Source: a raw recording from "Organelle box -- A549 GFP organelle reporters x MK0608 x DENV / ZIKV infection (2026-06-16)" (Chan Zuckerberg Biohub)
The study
Live human A549 lung adenocarcinoma cells carry one GFP organelle marker and one mCherry virus reporter. Wells combine infection (dengue, Zika or none) with MK-0608, a chemical inhibitor of viral genome replication, or its solvent DMSO.

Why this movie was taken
It is one of 16 fields of well D3 (dengue virus plus 30 µM MK-0608); uninfected and DMSO wells were filmed for comparison. Fields of one well may overlap and are not independent replicates. Nobody chose this field for what it shows. Top left: GFP-G3BP1, a stress granule marker (maximum projection, perhaps not the cells' whole depth). Top right: label-free phase, one plane. Bottom left: mCherry pAL40, a dengue infection sensor; from general knowledge, not the record, such sensors are anchored in the endoplasmic reticulum and move to the nucleus once cut by viral protease. Bottom right: merge, GFP green, mCherry magenta. Spinning-disk confocal, 0.353 µm per pixel, 4 frames at 0, 6, 12 and 18 h after the first; filming began a few hours after virus was added, dose not given. Fixed contrast, gamma 0.7; bright parts can saturate. Bleaching, drift and focus are uncorrected. Cells can move, divide or detach unseen between frames.

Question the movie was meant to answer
With virus and MK-0608 both present, do the distribution and brightness of G3BP1 and of the sensor change over 18 h, in which cells, and does the cell layer change?

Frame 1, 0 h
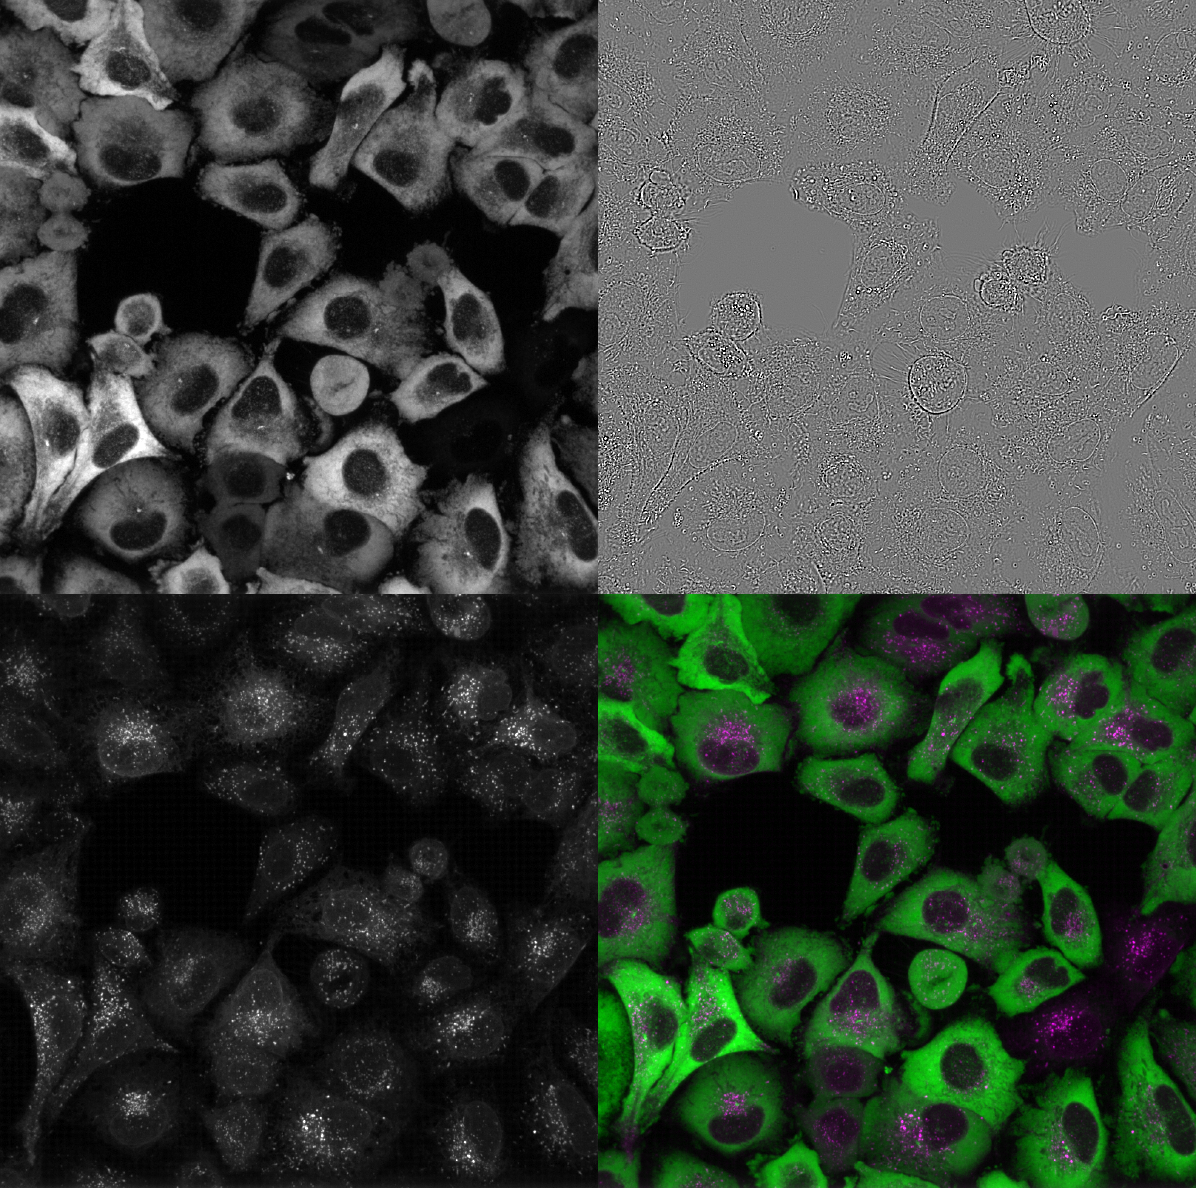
A549 cells here form a patchy epithelial layer carrying two reporters. G3BP1 is an RNA-binding protein that normally sits dispersed in the cytoplasm; when translation initiation stalls, it condenses with untranslated mRNA into stress granules. Dengue's RNA genome is translated at the endoplasmic reticulum into a polyprotein that the viral NS2B-NS3 protease helps cut; if the sensor works as expected, that protease would also free mCherry to enter the nucleus. MK-0608, known from other work as a chain-terminating adenosine analogue, should stop genome copying and so keep protease scarce, although incoming genomes could still be translated.

At present the cells look unstressed. G3BP1 is smooth through the cytoplasm and largely excluded from nuclei, with only an occasional bright dot and no fields of granules; its level varies greatly between cells, probably through unequal reporter expression. The sensor lies mostly in puncta clustered beside nuclei, over a faint cytoplasmic haze, and no nucleus is clearly filled. The puncta may be lysosomes holding degradation-resistant mCherry, so they do not report infection. One rounded cell, tethered by retraction fibres, has a dark central bar in G3BP1 that fits a metaphase plate, and small paired round cells may be recent daughters, so the population appears to be cycling.

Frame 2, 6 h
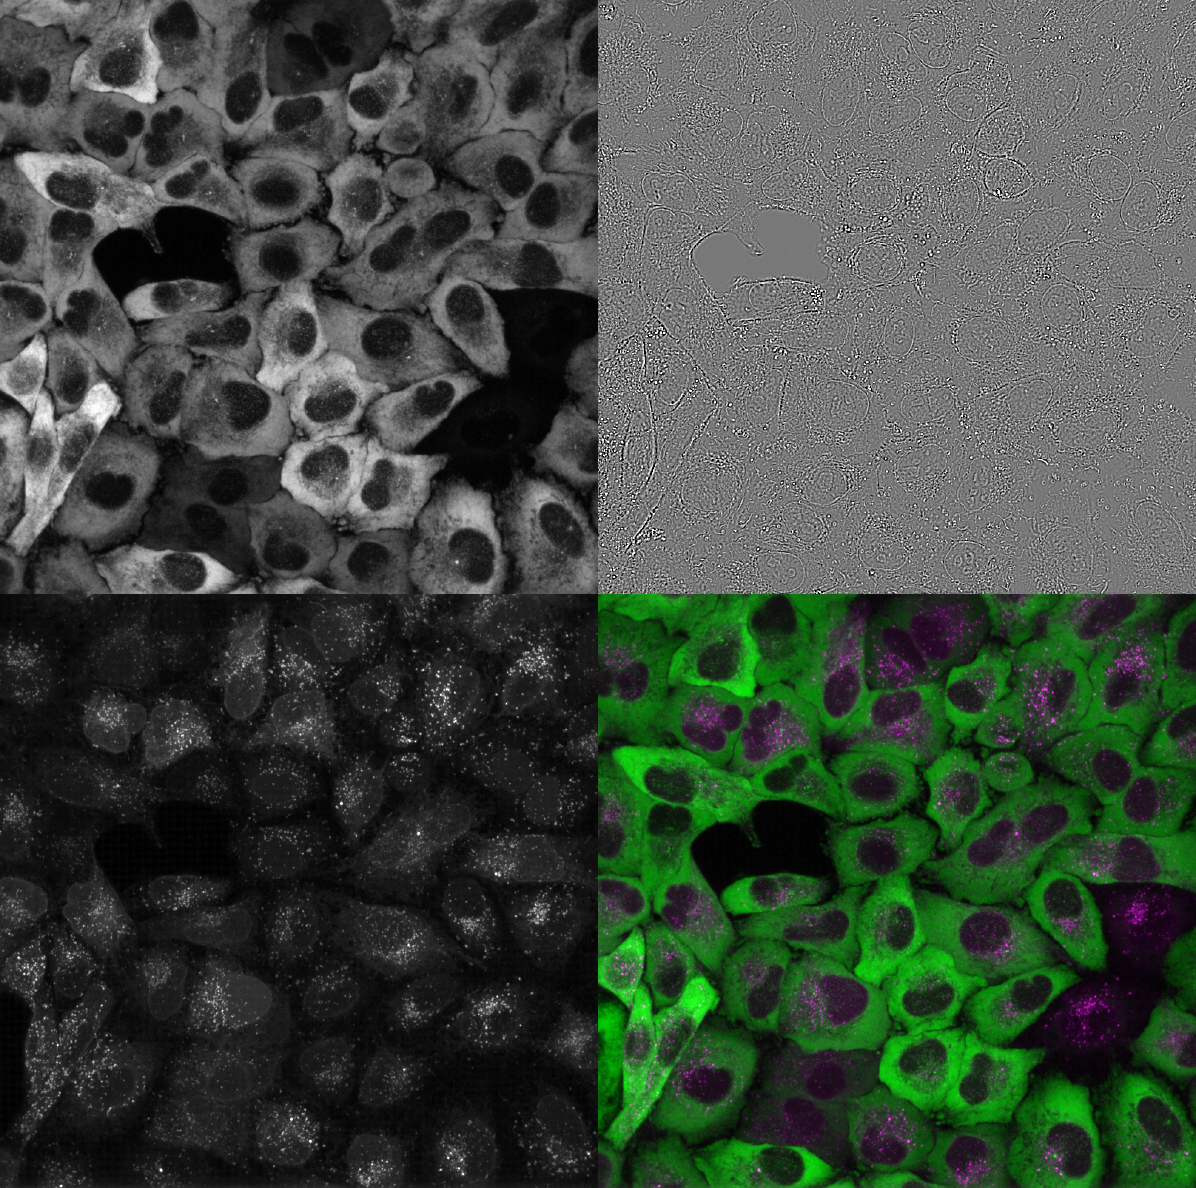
The epithelial layer is closing its gaps: cells have spread, crawled and probably divided into the free space, cutting bare area from about 13% to 2% of the field and leaving one small hole where a thin protrusion reaches in from its upper border. The smooth, concave edges beside it suggest cells under tension, perhaps held by actin bundles, though actin is not labelled. The metaphase-like cell is no longer round, and a pair of G3BP1-rich cells sits where one bright cell stood, which fits division, although neither event was caught. The earlier small round pairs have gone, probably by flattening. Two touching round cells now lie where a flat cell had spread, so they are probably a new pair of daughters, though cells could have moved in.

G3BP1 stays smooth in the cytoplasm with only isolated dots, so there is no sign of a broad translation arrest. The sensor remains mainly in perinuclear puncta, but one nucleus, in a large cell just above the two G3BP1-dim neighbours, is now smoothly filled to about twice its own cytoplasm and well above the nuclei around it, which no nucleus was at the start. Protease has probably begun to cut sensor in this cell; the others stay near their starting state. Such sparse cleavage fits MK-0608 limiting viral protein, but equally fits an early stage. Infected fields without the drug already have more filled nuclei at this time, which favours a delay.

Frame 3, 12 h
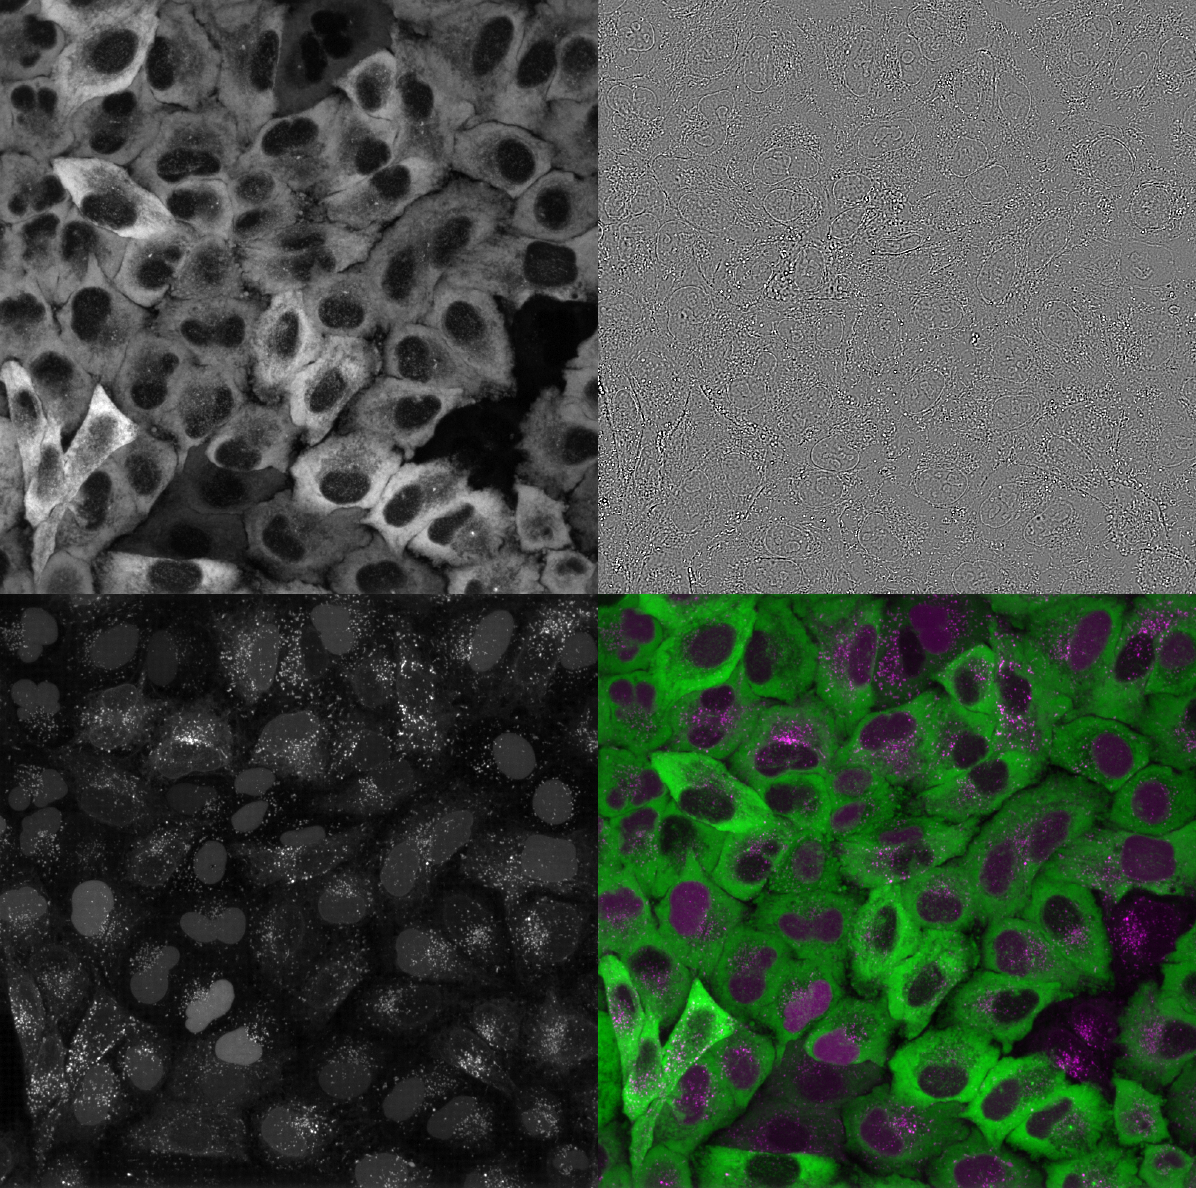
Dengue protease activity has probably spread to about half the cells. Numerous nuclei now hold smooth mCherry well above their cytoplasm, while others remain little filled. The two strongest are neighbours where the single filled nucleus lay at 6 h, so they may be its daughters, although division was not caught. Cut, soluble sensor entering nuclei would produce this pattern, as shown for a similar reporter anchored in the endoplasmic reticulum (PMC9640912), and its unevenness suggests cells differ in infection timing, viral protein load or sensor level. Perinuclear puncta persist, which fits a separate, perhaps lysosomal, pool.

MK-0608 has therefore not kept the sensor silent. Incoming genomes may have been translated enough to make protease, or replication may be incompletely blocked; sensor cleavage cannot separate these. Host cleavage is unlikely, because uninfected fields with and without the drug show no such filling. Infected fields without the drug have about nine in ten or more nuclei filled by now, so the drug probably delays the signal.

G3BP1 remains diffuse, with isolated dots, even in cells with bright nuclei, so sensor cleavage does not coincide with visible stress granules. In cultured liver cells dengue suppresses granule assembly (PMC5225315), so their absence does not mean no infection. Meanwhile the layer has sealed its hole, with cells now crowded over the site and no widespread rounding or loss.

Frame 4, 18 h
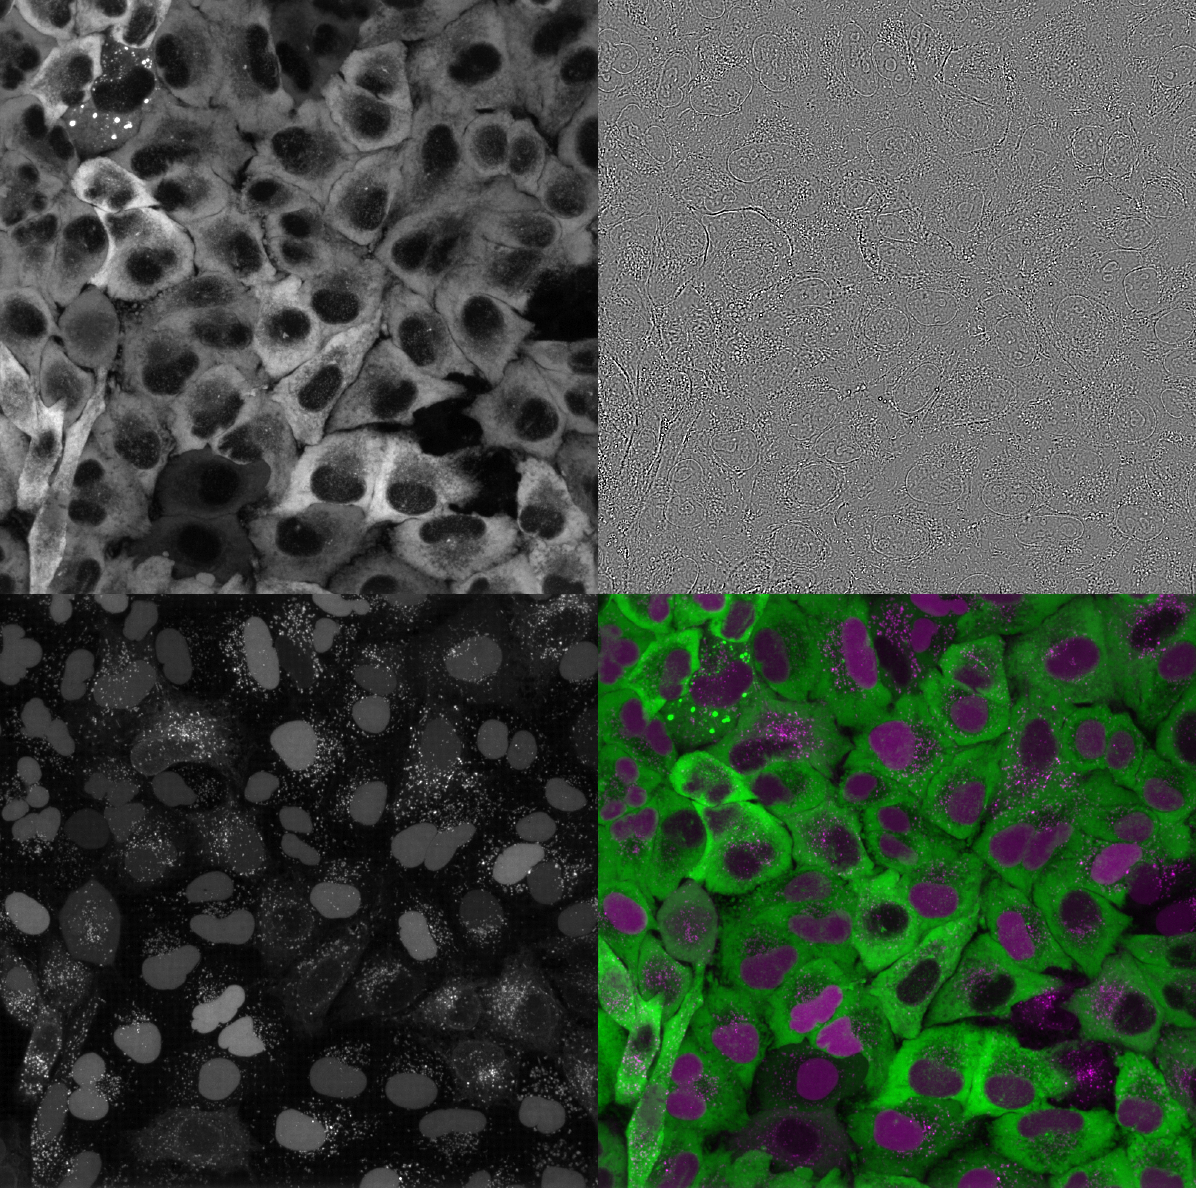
Sensor cleavage has spread and deepened: about three quarters of nuclei now hold smooth mCherry, many brighter than at 12 h, and the two strongest neighbours remain the brightest. Filled cells have lost most of the sensor haze from their cytoplasm, while unfilled cells keep it, as expected if one pool is converted into the other. Viral protease is probably still being made or still acting, although the stable cut product would also build up under constant protease. Some nuclei stay unfilled, so cells still differ. MK-0608 has not stopped this signal, but infected fields without it have nearly every nucleus filled, and more brightly, so the drug probably slows and weakens it.

One cell has now condensed G3BP1 into large, bright granules, leaving its remaining cytoplasm dimmer than in neighbours. This fits stress granules formed when translation stalls, perhaps after PKR senses viral double-stranded RNA, but another stress could do it. Its nucleus is filled only to about the field's median, while cells with brighter nuclei keep G3BP1 diffuse, so granules do not track cleavage. Several cells in each infected field without the drug have such granules, and none stands out in uninfected fields, so infection is a likely trigger.

The layer stays nearly continuous: G3BP1-dark patches contain sensor puncta, so they are probably non-expressing cells. One oval cell has lost its sharp nuclear exclusion of G3BP1, and its sensor spreads evenly through the whole cell. Mixing in both directions suggests that its nuclear envelope has opened, probably on entering mitosis, which would let already cut sensor out.

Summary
A549 cells here carry G3BP1, which condenses into stress granules when translation stalls, and a sensor expected to release mCherry into nuclei when dengue protease cuts it. Protease comes from translated viral RNA, so MK-0608, by blocking genome copying, should limit it. At 0 h the cells formed a gapped layer, with diffuse G3BP1 and sensor mainly in perinuclear puncta. By 6 h they had spread, and probably divided, to leave one hole, and a single nucleus was clearly filled with sensor. By 12 h the hole had closed and about half the nuclei held smooth mCherry. By 18 h about three quarters did, and more strongly, so probable cleavage had begun in at least one cell by 6 h, spread mainly between 6 and 12 h, and its product accumulated. G3BP1 stayed diffuse except in one cell, which formed large granules by 18 h. Puncta persisted, perhaps as lysosomal mCherry. The layer remained nearly continuous, without widespread rounding or loss, so probable infection had not visibly damaged it.

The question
Largely answered for this field. The sensor clearly changes: it is punctate at 0 h, fills one nucleus clearly at 6 h, about half by 12 h and three quarters by 18 h, though some cells remain unfilled. G3BP1 keeps its cytoplasmic distribution and shows no obvious overall brightness trend; only one cell has prominent granules, at 18 h. The layer closes its gaps between 0 and 12 h and persists. One uninfected field with DMSO and one with MK-0608 show no nuclear filling over 18 h, so the signal depends on infection. Two dengue fields with DMSO fill sooner (about nine in ten nuclei or more by 12 h), reach brighter nuclei and have more cells with granules. MK-0608 therefore probably delays and weakens the sensor signal without abolishing it. Whether the remaining signal comes from incoming RNA or from residual replication is not shown. Each condition is one well, its fields are not independent, another field of this well had only about a quarter of its nuclei filled at 12 h, and gaps are six hours.

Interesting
1. Cells with filled nuclei at 18 h have about one third of the cytoplasmic sensor signal of unfilled cells, and infected cells without the drug show the same loss. This fits conversion of a cytoplasmic pool into nuclear product. Confidence is high for the association and moderate for the cause; test a cleavage-resistant sensor or protease inhibitor.

2. Two adjacent G3BP1-dim cells near the lower edge, together since 0 h and perhaps sisters, differ at 18 h: one nucleus is filled, the other is not, although neither stood clearly above its cytoplasm at 12 h. Similar reporter level and contact did not give them the same outcome, perhaps because of chance infection or different viral RNA loads. The difference is clear, its cause unknown; frequent imaging with lineage tracking, then viral RNA FISH and NS3 staining, could separate these.

3. Many nuclei are lobed or appear multiple, including some at 0 h, before obvious cleavage, and uninfected wells have them too. A549 aneuploidy or faulty division could explain this, and virus is not needed for it, though it could add to it. Confidence is high for the shape, low for cause; compare DNA and lamin staining across wells.

